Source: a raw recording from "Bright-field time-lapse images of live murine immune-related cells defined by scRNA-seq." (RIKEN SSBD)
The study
The depositors filmed single live mouse cells without labels, then isolated each with an automated cell picker and profiled it by single-cell RNA sequencing, which gave its type. One set covers three cell lines (T cell, leukemia, hematopoietic progenitor), the other primary blood mononuclear cells (CD4+ T, CD8+ T and B cells).

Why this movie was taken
It is one of many recordings pairing a cell's appearance over time with its sequencing-defined type, and was not chosen for any event. The target cell was assigned to the leukemia line; the lines were apparently imaged as a mixture (inferred from the file name). Single panel, greyscale bright field, one focal plane, Nikon Ti2-E inverted microscope, 20x objective. Brightness is optical contrast and depends on focus; there is no reporter. 30 frames, 1 min apart, 0 to 29 min. The field is 32 x 32 µm, enlarged 4x to 400 x 400 px (0.08 µm per pixel), with fixed contrast and no frames dropped or averaged. The crop appears re-centred on the cell in each frame (inferred), so travel cannot be read and surrounding objects may shift. Any other cell in view is of unknown type. No treatment or stimulus is recorded; medium, temperature and substrate are unknown.

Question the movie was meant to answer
What do the shape, outline and internal texture of this cell look like over 29 min, and do they change?

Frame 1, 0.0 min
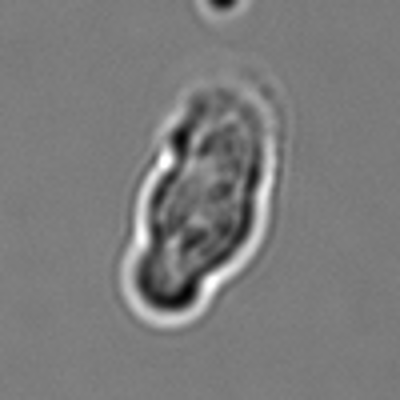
This is a single living mouse cell that sequencing later assigned to the leukemia line. Like other blood-lineage cells, it should have a thin actin cortex under the membrane, a large nucleus, and a cytoplasm packed with mitochondria and vesicles. In migrating leukocytes, actin polymerization pushes a flat, thin front forward while myosin II contraction squeezes the rear into a rounded tail, the uropod. Suspended cells without that polarity stay near-spherical. With no label and no recorded stimulus, the movie asks whether shape, outline and internal texture change spontaneously over 29 minutes.

The cell is already strongly polarized, roughly 19 µm long and 9 to 10 µm wide. One end is broad and low in contrast, with a faint fringe beyond it, as expected of a thin, spread lamella. The opposite end is a smooth, strongly refracting knob about 5 µm across, set off by a neck, so it is probably thick and rounded. This resembles a front and a uropod, but a bleb could also make such a knob, and one frame cannot show which way the cell is moving, if at all; persistence of the knob will help decide. The body between them holds mottled granules and organelles, without a clearly resolved nucleus. The continuous outline and textured interior suggest an intact cell.

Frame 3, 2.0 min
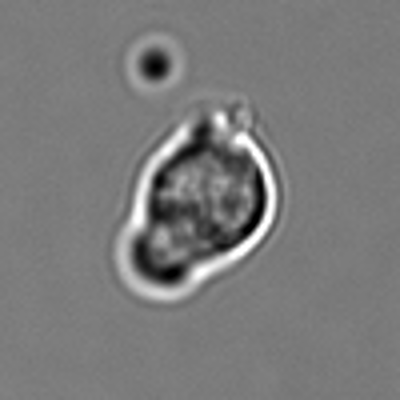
The cell crawls toward its front and remodels that front as it goes. Its centre advances about 3 µm in the first minute and 4 to 5 µm in the next, measured against the fixed background, in which the small round object ahead keeps its place. Within the first minute the rear moves up by nearly 4 µm while the front edge falls back slightly. The thin lamella is thereby lost and the body rounds to about 10 µm across, leaving a fine spike at that pole, probably a filopodium or retraction fibre. By 2 min the same pole tapers into a small, irregular, ruffled protrusion, as expected if actin polymerization has restarted there.

The knob follows at the opposite end, covering about 8 µm in two minutes. Its neck is sharpest at 1 min, which fits cortical contraction squeezing the rear forward, then widens by 2 min as mottled cytoplasm extends into the knob. Bleb retraction typically takes 1 to 2 min (PMC4632591), so a knob that persists and trails the movement mildly favours a uropod, though a long-lived bleb remains possible.

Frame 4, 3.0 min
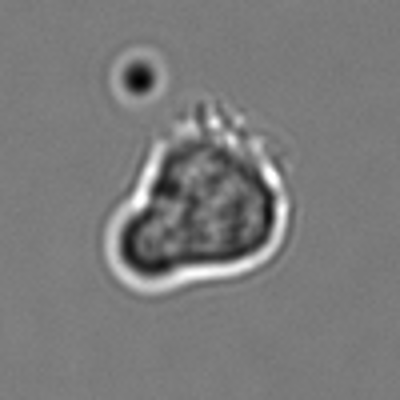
The cell is rebuilding its front and slowing down. The narrow, ruffled tip has broadened into a ragged, low-contrast margin about 8 µm wide, roughly double its width a minute ago, with several short ridges or spikes. This supports actin polymerization having restarted at this pole, probably making ruffles with filopodia-like spikes, though some spikes could be retraction fibres from the earlier lamella. The strong refracting rim is missing only here, as expected if this margin is thin and the rest of the cell thick.

The knob persists but is less separate. The rear edge has flattened beside it, mottled cytoplasm fills more of it, and the body has become roughly triangular. Rear constriction has probably relaxed; whether the knob is being drawn into the body cannot be told from one frame.

The knob moves up by about 2 µm, but the cell's centre advances only about 1.5 µm, roughly a third of the previous minute's step. This step is therefore mostly shape change.

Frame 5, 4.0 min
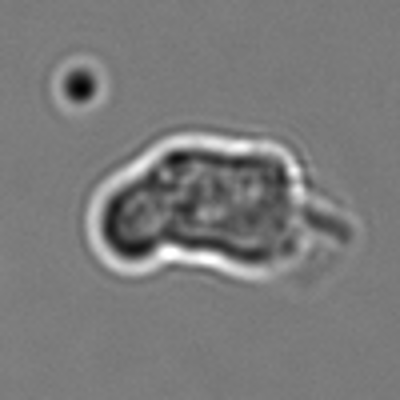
The cell has turned its front and is now lined up along a new axis. The ragged margin is gone, replaced by a smooth, strongly refracting edge, while a finger about 4 µm long with a faint, thin veil beside it now projects almost directly opposite the knob. The knob itself has shifted direction only slightly, so this is not simple rotation of the whole cell. Actin assembly has probably moved to a new site, or the old margin swept round the edge; one-minute sampling cannot separate these. The finger may be a folded ruffle seen edge-on or a narrow pseudopod.

The rear lobe remains about 5 µm wide, indented on one side and filled with mottled cytoplasm. Its persistence through the turn favours a uropod.

The cell also travels. Its rear lobe advances about 4 µm and its centre 5 to 6 µm, broadly toward the new front, while the small object stays fixed in the background. The turn is therefore followed by real movement, not only by a change of shape.

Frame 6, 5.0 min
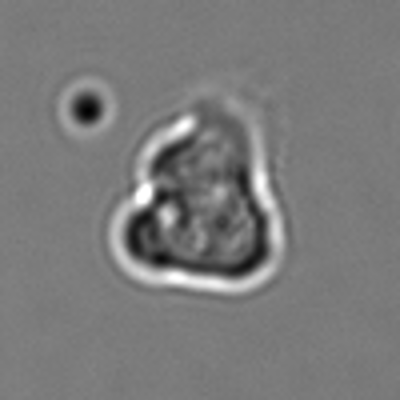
The cell has turned its front again, by more than 90°, and abandoned the finger it had just made. A cone now rises from what was its flank, reaching about 5 µm farther than that edge did relative to the small object. Mottled cytoplasm fills it, and its tip loses the refracting rim and fades into a thin veil, as expected of a flat, probably actin-driven lamella. The former front has withdrawn by 2 to 3 µm into a smooth, rounded corner, so protrusions probably compete and the new one prevailed; withdrawal probably needs actin disassembly or myosin contraction there.

The rear lobe stays within about 1 µm of its position relative to the object, but is now one of two broad rear corners. A sharp indentation separates it from the cone, while the notch on its opposite side has nearly flattened. Its persistence still permits a uropod, but polarity is less stable than I implied, and the shift toward the previous front was not sustained.

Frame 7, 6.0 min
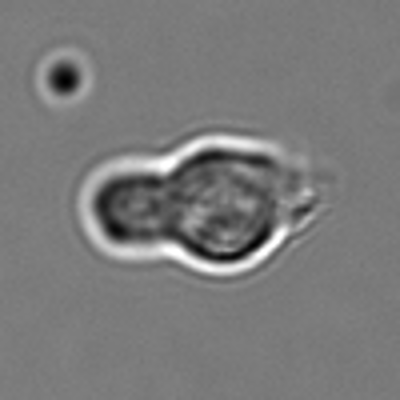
The cell has switched fronts again, withdrawing its cone and restoring a straight axis from rear lobe to front. Measured from the small object, the cone's flank has pulled back by 6 to 7 µm into a smooth, refracting edge. A ragged tip with spikes and a faint veil now reaches about 5 µm beyond the former side of the cell, almost directly opposite the rear lobe. Actin assembly has probably been lost at the cone and renewed here, though the cone could have swung round between frames.

The rear lobe stays within about 1 µm of its position relative to the object, and shallow notches on both sides form a neck again, probably through cortical contraction. This refines my last note: the front is unstable, but the rear is comparatively fixed, which favours a uropod, perhaps one held by adhesion. The cell is again about 19 µm long, mainly by extending forward around this rear rather than by clear migration.

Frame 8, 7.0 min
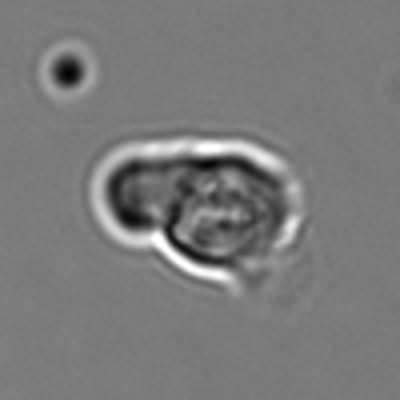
The cell is turning its front again, this time by roughly 50 to 60° rather than reversing it. The spiky tip opposite the rear lobe withdraws by 2 to 3 µm, and a refracting rim partly re-forms there. On the neighbouring flank the rim breaks, and a faint veil fans out about 3 µm. A veil this low in contrast is probably a thin lamella, with actin assembly spreading or sweeping sideways along the edge.

The rear lobe again stays within about 1 µm of its position relative to the small object, so it still behaves like a uropod. The neck has become one-sided: one notch flattens while the other sharpens, on the same side as the new veil. The cell has bent around that notch, with the body shifting about 1 µm toward the veil, perhaps through uneven cortical contraction. A dark arc now runs inward from the notch, probably a surface fold, though it could be the edge of the nucleus.

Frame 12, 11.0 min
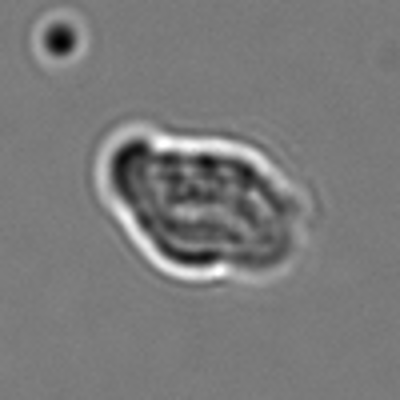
The cell builds its largest lamella so far, sweeps it across the front and then withdraws it, all without clearly moving its rear. At 8 min the veil is ridged and reaches about 5 µm past the thick body. By 9 min it is a smooth, continuous fan and the cell is about 21 µm long, which fits actin assembly spreading along a broad edge. At 10 min the veil lies on the opposite flank and granular cytoplasm fills a wide, rimless front. By 11 min only a small fringe remains, and the refracting edge has largely re-formed, probably as actin disassembly and cortical contraction overtook protrusion.

The rear lobe stays within about 1 to 2 µm of its place relative to the small object. Its neck tightens on both sides by 10 min, when the front is widest, then opens on one side. This further favours a uropod, perhaps adherent. The inward arc vanished within a minute as its notch flattened, so it was probably a surface fold rather than the nuclear edge.

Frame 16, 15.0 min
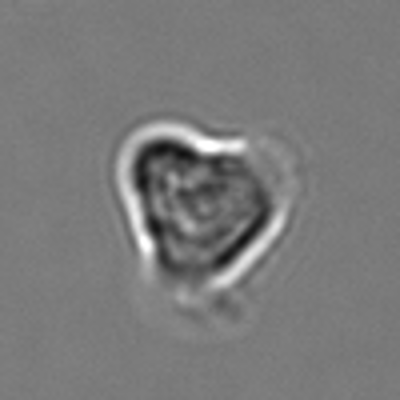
The cell releases its rear and resumes its travel after about 8 minutes held in one place, then pauses and splits its front in two. At 12 min a ruffled, ragged veil rebuilds opposite the rear lobe. Between 12 and 13 min, lobe and centre both advance about 5 µm toward this front, and the body moves over ground the veil had covered. The small object and a second, fainter speck keep their places in the background, so the cell itself has moved. Loss of rear adhesion plus myosin-driven rear contraction would fit. In neutrophils, too, the rear must break its contacts with the substrate before contraction can retract it (PMC3808352). Two necks pinch the elongated body, consistent with cortical constriction.

By 14 min the body is shorter and rounder, with a spiky veil sweeping along one side. By 15 min two veils protrude from separate corners, the larger ridged and reaching about 4 µm. A straight, refracting edge lies between them where the front had been. Actin assembly has probably split into competing sites, with tension straightening the edge between.

The lobe now shifts less than 2 µm a minute and the centre about 3 and then 1 µm, so the step has ended. The rear lobe persists but broadens, favouring a uropod whose anchorage is temporary.

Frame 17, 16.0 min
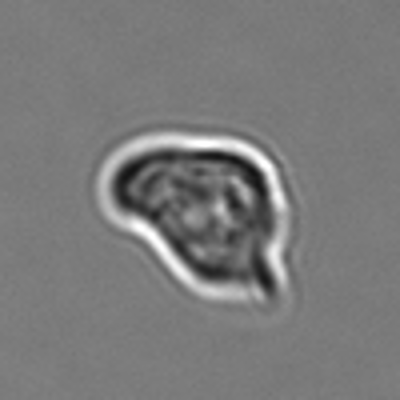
The cell leaps by more than half its own length, moving 12 to 13 µm within the minute, roughly toward the side where the larger, ridged veil stood. Rear lobe and body both move, so the rear has let go and the whole cell has advanced. The spot the larger veil's tip had reached now lies beneath the rear part of the cell, so that front was overrun rather than simply withdrawn; the smaller veil, off this path, is gone. Mouse T cells can crawl at up to 25 µm per minute (PMC9090490), so active crawling is plausible, although a loosened cell could also be carried partly by fluid, and the path within the minute is unseen.

Smooth, refracting edge now closes over most of the outline. A narrow, dark projection, about 3 to 4 µm long including its base, points out at the front corner. It may be a new pseudopod or a folded veil. A faint fringe beyond its tip could be a small remaining lamella, though defocus could add to it.

A rear lobe lies opposite this projection, with one flank nearly straight and a broad concavity on the other, so the cell bends the opposite way from before. The lobe cannot be followed through the leap, but the front-to-rear axis is re-established, which fits a uropod that moves with the cell.

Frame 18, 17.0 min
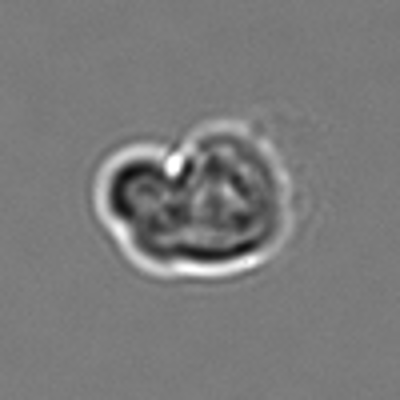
The cell keeps crawling, its centre moving about 5 µm and its rear about 6 µm in the minute, and turns its front again. The site of the narrow projection now lies along the lower margin of the advancing body, so the projection was probably taken in as the cell passed; it lasted no more than about two minutes. Roughly 60 to 90° round the edge, the rim weakens and breaks, with a faint, ragged fringe beyond it, as expected if actin assembly has restarted along a broad, thin lamella.

The rear lobe, still about 5 to 6 µm wide with a thick, dark margin, is now cut off by a cleft 2 to 3 µm deep on the side facing the new front. The opposite concavity shrinks to a shallow notch, so the cell has reversed its bend. As at 7 min, the sharp notch and new veil share a side, which hints that rear contraction and protrusion are coordinated, though bulging of the front alone could deepen the cleft. The very bright spot inside it is probably light focused between the two rounded surfaces, but a small vesicle or trapped particle is possible.

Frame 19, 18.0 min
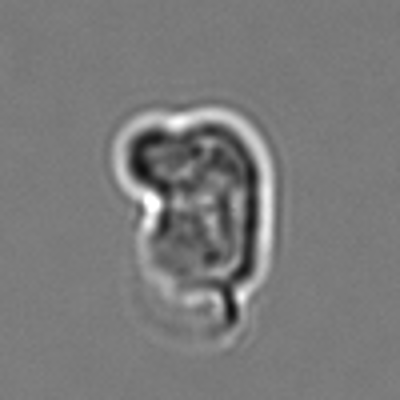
The cell abandons its newest front, builds a lamella more than 90° away along the formerly smooth, thick-looking flank, and moves 4 to 5 µm toward it. The old leading margin has closed into a continuous, refracting edge and lags behind where its fringe had reached, while a faint, rounded veil now extends about 4 to 5 µm beyond the granular body. A dark ridge about 3 µm long borders one side of the veil and is probably a fold or ruffle. Actin assembly has probably stopped at one site and restarted at the other within a minute, and the cell lengthens to about 19 µm as its rear follows by only about 3 µm.

The rear lobe persists, but its deep cleft has opened to a shallow notch and the opposite notch has deepened, so the bend reverses again. Whole-cell rotation alone would not swap these sides. Cleft and veil again share a side, strengthening the suggested link between them, though not its cause. The bright spot now lies in the new cleft, favouring focused light over a trapped particle.

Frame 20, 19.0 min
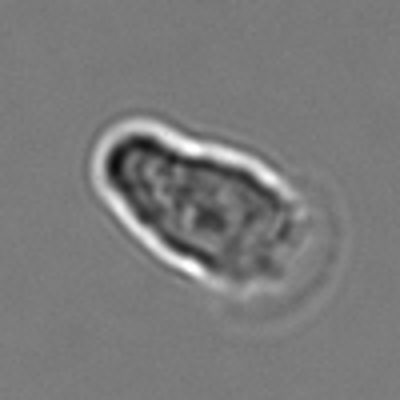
The cell advances about 8 µm with its rear in step, straightens into a single front-to-rear axis and spreads its lamella into a broad fan directly opposite the rear lobe. The veil is now about 13 µm across, reaches roughly 4 µm beyond the granular body and has a smooth, rounded margin, like the fan at 9 min. Actin assembly has probably spread from the previous front toward the side where the dark ridge stood, since the tip of the old veil lay on ground the cell has now left uncovered. That ridge is gone, so it was probably a fold or ruffle that flattened or withdrew. Granules stop at the base of the veil, as expected if a thin, dense actin network excludes organelles.

The cleft opens almost completely, leaving shallow notches on both flanks, and the cell lengthens to about 21 µm. The bright spot disappears with the cleft, further favouring focused light. A large veil without a deep cleft weakens my suggested link between rear contraction and protrusion; clefts may simply form when an off-axis front bends the cell. The rear lobe persists as a blunt, thick, refracting end that travels nearly as far as the cell's centre, still consistent with a uropod.

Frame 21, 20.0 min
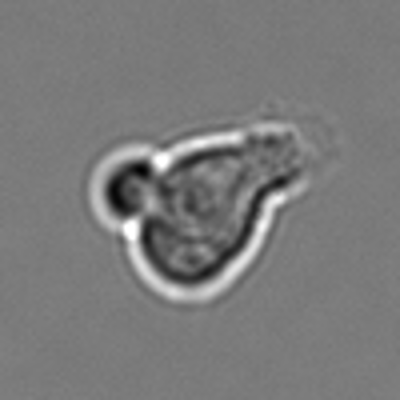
The cell drops its broad fan within a minute and pushes out a narrower pseudopod, its front turned by about 60° from the fan. Smooth, refracting edge closes over most of the fan's former base, and that flank bulges as a thick, rounded shoulder, as expected if the thin margin was pulled back and cytoplasm displaced sideways. The pseudopod is about 4 to 5 µm wide and, unlike the fan, filled with fine granules. A faint, spiky veil beyond it probably marks renewed actin assembly.

The rear lobe is again a compact knob about 5 µm across, with sharp clefts on both sides of its neck. Bending toward an off-axis front should deepen mainly one side, so this weakens my last explanation and favours a contractile, ring-like constriction, probably myosin-driven, although the swelling shoulder may deepen its own cleft. Such contraction could help push cytoplasm into the pseudopod, but flow is not resolved. Bright spots in both clefts again fit focused light.

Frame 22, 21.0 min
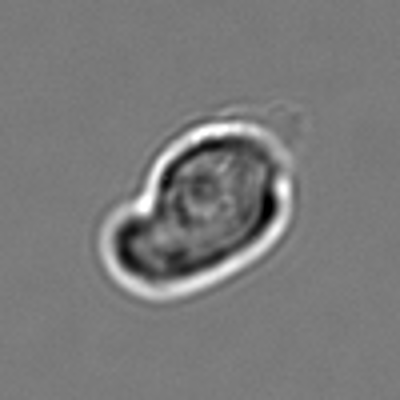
The cell moves about 8 µm in the direction its pseudopod had pointed and arrives as a compact bean shape. The spot the pseudopod's tip had reached, and even the veil beyond it, now lies beneath the body. The pseudopod was therefore not withdrawn: granular cytoplasm advanced along it, and the rear came forward by as much. This fits a pseudopod that attached and held while rear contraction brought the cell up behind it, though neither adhesion nor contraction is seen directly. Refracting edge now closes across most of the front, with a slight dent on one side, and only a faint, spiky veil reaches about 2 to 3 µm beyond it, so actin assembly there is probably weak at this moment.

The compact rear knob is replaced by a lobe about 7 µm wide with one cleft; the other flank is smooth from end to end. The knob has probably merged with the neighbouring shoulder as their shared cleft opened. Alternatively, the knob was absorbed and the shoulder became this lobe, so uropod continuity is uncertain for this step. In either case the ring-like constriction I favoured was brief, or one of its two clefts was made by the bulging shoulder.

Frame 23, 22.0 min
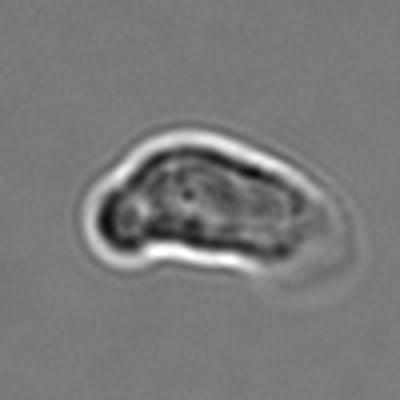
The cell keeps crawling, about 7 µm in the minute, and lengthens again as it spreads a smooth, fan-like lamella about 70° round from the spiky veil. That veil has vanished, and its old tip lies just outside the refracting edge of the flank. The new fan is roughly 10 µm across and extends 3 to 4 µm beyond the granular body, with organelles still mostly excluded from it. Actin assembly has therefore probably restarted along a neighbouring stretch of edge rather than rebuilt the old veil. The body lengthens from about 16 to 18 or 19 µm, and to about 20 µm with its fan, because the front advances farther than the rear, which moves about 6 µm; flank contraction may help send cytoplasm forward.

The rear lobe is again a knob about 5 µm wide at the same end. This makes uropod continuity more likely than my last note allowed, though a new lobe could have formed there unseen. The deep cleft has opened while the formerly smooth flank now curves inward, so the bend reverses again. The knob holds a small ring-like structure, possibly a vesicle.

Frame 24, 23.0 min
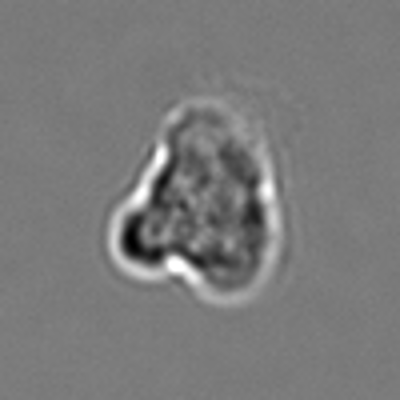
The cell pulls its rear forward and leaps again, its centre moving about 11 µm and its rear knob about 13 µm within the minute, in the direction of the fan. The fan did not simply withdraw: the place its tip had reached now lies beneath the thick body, whose leading edge is about 3 µm past it. The long shape was lost mainly because the rear caught up, as expected of strong rear contraction after adhesion is released, though fluid could help carry a loosened cell.

The arriving cell spreads sideways. The body measures about 13 µm along its former axis and about 16 µm across it, where it had been 10 to 11 µm wide. A broad, granule-filled lobe with a weak rim and a faint, ragged fringe about 1 to 2 µm beyond it points more than 90° away from the fan. Actin assembly has probably moved there, while cytoplasm brought up from behind swells the lobe.

The rear knob keeps its size, its thick, dark margin and probably its small ring-like structure, which supports its continuity as a uropod. Its cleft deepens on the side away from the new lobe, beside a rounded shoulder. This further weakens my earlier link between cleft and new protrusion on the same side; a swelling shoulder could explain this cleft.

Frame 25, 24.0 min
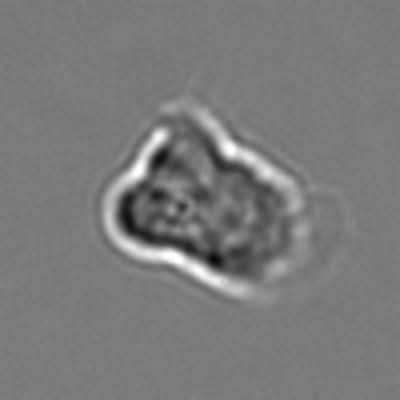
The cell returns its front to roughly the side where the earlier fan stood, and abandons the sideways lobe before it becomes established. A thin, smooth-margined lamella, about 9 µm across, now reaches 3 to 4 µm beyond the granular body, opposite the rear lobe. The refracting rim is broken at its base, as expected if actin assembly has restarted there. The sideways lobe shrinks from about 8 to 4 µm wide, leaving a tapered cone with a weak rim and a faint spike, probably a retraction fibre or filopodium. A new notch indents its front-facing side, consistent with cortical contraction moving cytoplasm back toward the renewed front, and the cell is again about 20 µm long.

The rear lobe persists as a broader, thick end, while its cleft nearly flattens as the neighbouring shoulder merges into a straight flank. That supports the swelling shoulder as the source of the cleft. A small ring now lies deeper in the body; if it is the same vesicle, it moved inward, so it was a poor marker of uropod continuity.

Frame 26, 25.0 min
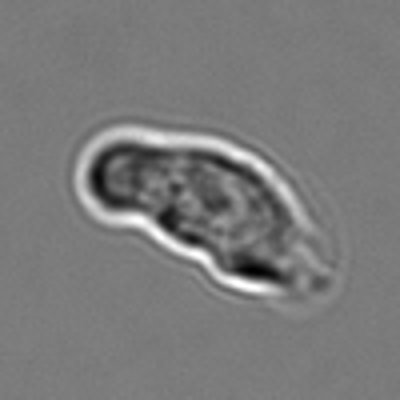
The cell keeps its front and commits to one axis, absorbing the sideways cone as it stretches from about 20 to 22-23 µm and advances. Its leading tip reaches about 8 µm beyond where the fan's tip had been, while the rear follows by only about 3 µm, so the cell lengthens by forward extension. The cone's former flank is now a smooth, continuous refracting edge and the body is only about 8 µm wide, as expected if cortical contraction pulled the side protrusion in and cytoplasm spread along the long axis. The lamella shifts by only about 20° and still extends roughly 4 µm, so actin assembly has probably continued along nearly the same edge. Ridges and a small, dense spot now lie inside the previously featureless veil, probably ruffles or cytoplasm entering its base.

The rear is a rounded, thick-looking lobe about 6 µm wide. It probably remains the uropod, though the cone could have merged into it. Two shallow notches indent one flank only, favouring uneven contraction or bending over a complete ring. The small ring-like structure can no longer be identified, so it says nothing about rear continuity.

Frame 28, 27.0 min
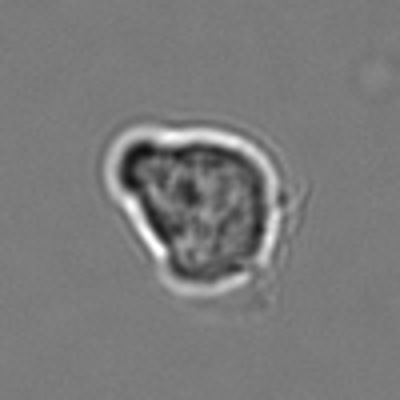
The cell loses its stretched shape because its rear catches up, and then it stops. By 26 min the rear lobe has come forward about 8 µm and the centre about 7 µm, roughly along the axis of the previous front. The former leading tip is now covered by the granular body, which has rounded to about 11 µm wide. A faint, broad fan still reaches about 4 µm beyond it on nearly the same axis. Cytoplasm therefore moved forward rather than drawing back, probably as rear adhesion yielded to contraction, with actin at the margin persisting or renewing.

By 27 min the cell has moved less than 1 µm further, and the fan has collapsed where it stood into ragged ridges and spikes, probably folded veil and retraction fibres. Refracting edge closes over most of its base, leaving a narrow gap at one corner. A blunt lobe with a weaker rim now bulges from the neighbouring flank, with a faint fringe beyond it and a notch on its rear-facing side. Displaced cytoplasm could form this bulge, perhaps alongside a new, weak actin front. The single axis therefore lasted only about two minutes.

The rear knob persists with a thick, dark margin, supporting continuity as a uropod, and is again at rest.

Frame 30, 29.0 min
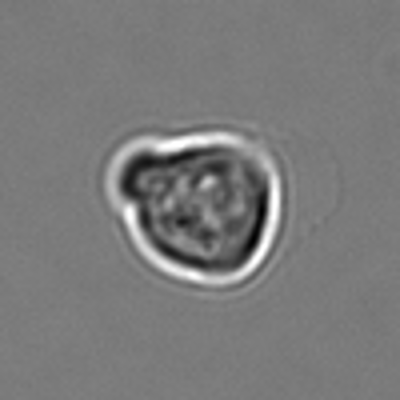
The cell stretches into one last short-lived front, then recoils and spreads a new lamella to one side, without leaving its place. By 28 min it is about 20 µm long, with a thick, tapering spike at one front corner and a ragged veil along the rimless edge beside it. That supports the weak actin front I suggested near the 27 min bulge; the spike may be a folded veil or narrow pseudopod. Granules crowd the rear, leaving a smoother oval zone ahead that could be the nucleus.

By 29 min spike and veil are gone, and the thick body is only about 14 by 12 µm, consistent with cortical contraction. A very faint, smooth fan reaches about 4 to 5 µm past a partly weakened rim, turned by roughly 50 to 60°. Actin assembly has probably moved there.

The rear knob merges into a broad end at 28 min, then re-forms at the same pole with a notch, favouring a uropod that changes shape. Since 27 min it has moved only about 1 µm or less per minute, as has the cell's centre, so the front again probes around a stationary rear, much as it did from 4 to 12 min.

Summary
This leukemia-line cell behaves like a polarized, crawling leukocyte that alternates between runs and stops. In such cells, actin assembly pushes out a thin lamella while myosin contraction rounds and retracts the rear; both mechanisms are inferred here, since nothing is labelled. Measured against the fixed background, the cell ends about 77 µm from where it began. It advances about 14 µm from 0 to 4 min, then holds its rear nearly still from 4 to 12 min while the front turns, sweeps and spreads around it. It releases the rear with a 5 µm step at 12 to 13 min and pauses with two veils at 15 min. It then covers about 62 µm from 15 to 26 min, including leaps of 11 to 13 µm at 15 to 16 and 22 to 23 min and pauses at 19 to 20 and 23 to 24 min. From 26 to 29 min it stays in place, ending about 14 by 12 µm with a faint new fan. Fronts keep roughly one side for two or three minutes at most (0 to 3, 11 to 14, 24 to 26 min). A thick rear lobe, probably a uropod, recurs at the trailing end, though its continuity is uncertain at 16, 21 and 28 min.

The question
The movie answers clearly for shape and outline. Both change nearly every minute, between elongated (0, 25, 28 min) and compact forms (17, 29 min), with length ranging from about 14 to 23 µm, veils included. The outline is a smooth, refracting rim where the cell is probably thick; it weakens or breaks at most active fronts, where a faint veil extends beyond it (22 min). Several shortenings happen because the rear catches up with the front (23, 26 min). Texture is answered only partly. The interior stays mottled and granular, and the granules are redistributed, but one focal plane and one-minute sampling prevent tracking organelles or identifying the nucleus. Paths within a minute are unseen, and partial carriage by fluid during the largest leaps cannot be excluded, although specks in the background stayed put (23 to 25 min). One cell cannot show whether this behaviour is typical of the leukemia line.

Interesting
1. The front probes in several directions around a stationary rear, and long travel comes when the rear lets go (4 to 13 min, again 26 to 29 min). Mouse T cells in collagen also run and stop, and can extend and retract several fronts around a static uropod before committing (PMC9090490). I am confident of the pattern, less so that adhesion holds the rear. Test with labelled actin, myosin II and a uropod marker such as CD44 or phosphorylated ERM, plus interference reflection imaging of adhesion.

2. Some fronts are abandoned (the fan at 19 to 20 min) while others are followed by the whole cell, which moves over the ground they had reached (20 to 21, 22 to 23 min). Protrusions may compete through membrane tension while local inhibition destabilizes each front, as proposed for neutrophil-like cells (PMC10553818). Confidence in the mechanism is moderate at best, because a sweeping front could look like a new one. Test with imaging every few seconds, Rac and tension reporters, and Arp2/3 inhibition.

3. Clefts at the rear neck deepen, switch sides and open within a minute (17 to 20 min). They could reflect local myosin contraction or merely bending and shoulder swelling; confidence in the mechanism is low, as side preference was inconsistent. Test with myosin imaging, ROCK inhibition or blebbistatin, and three-dimensional imaging.

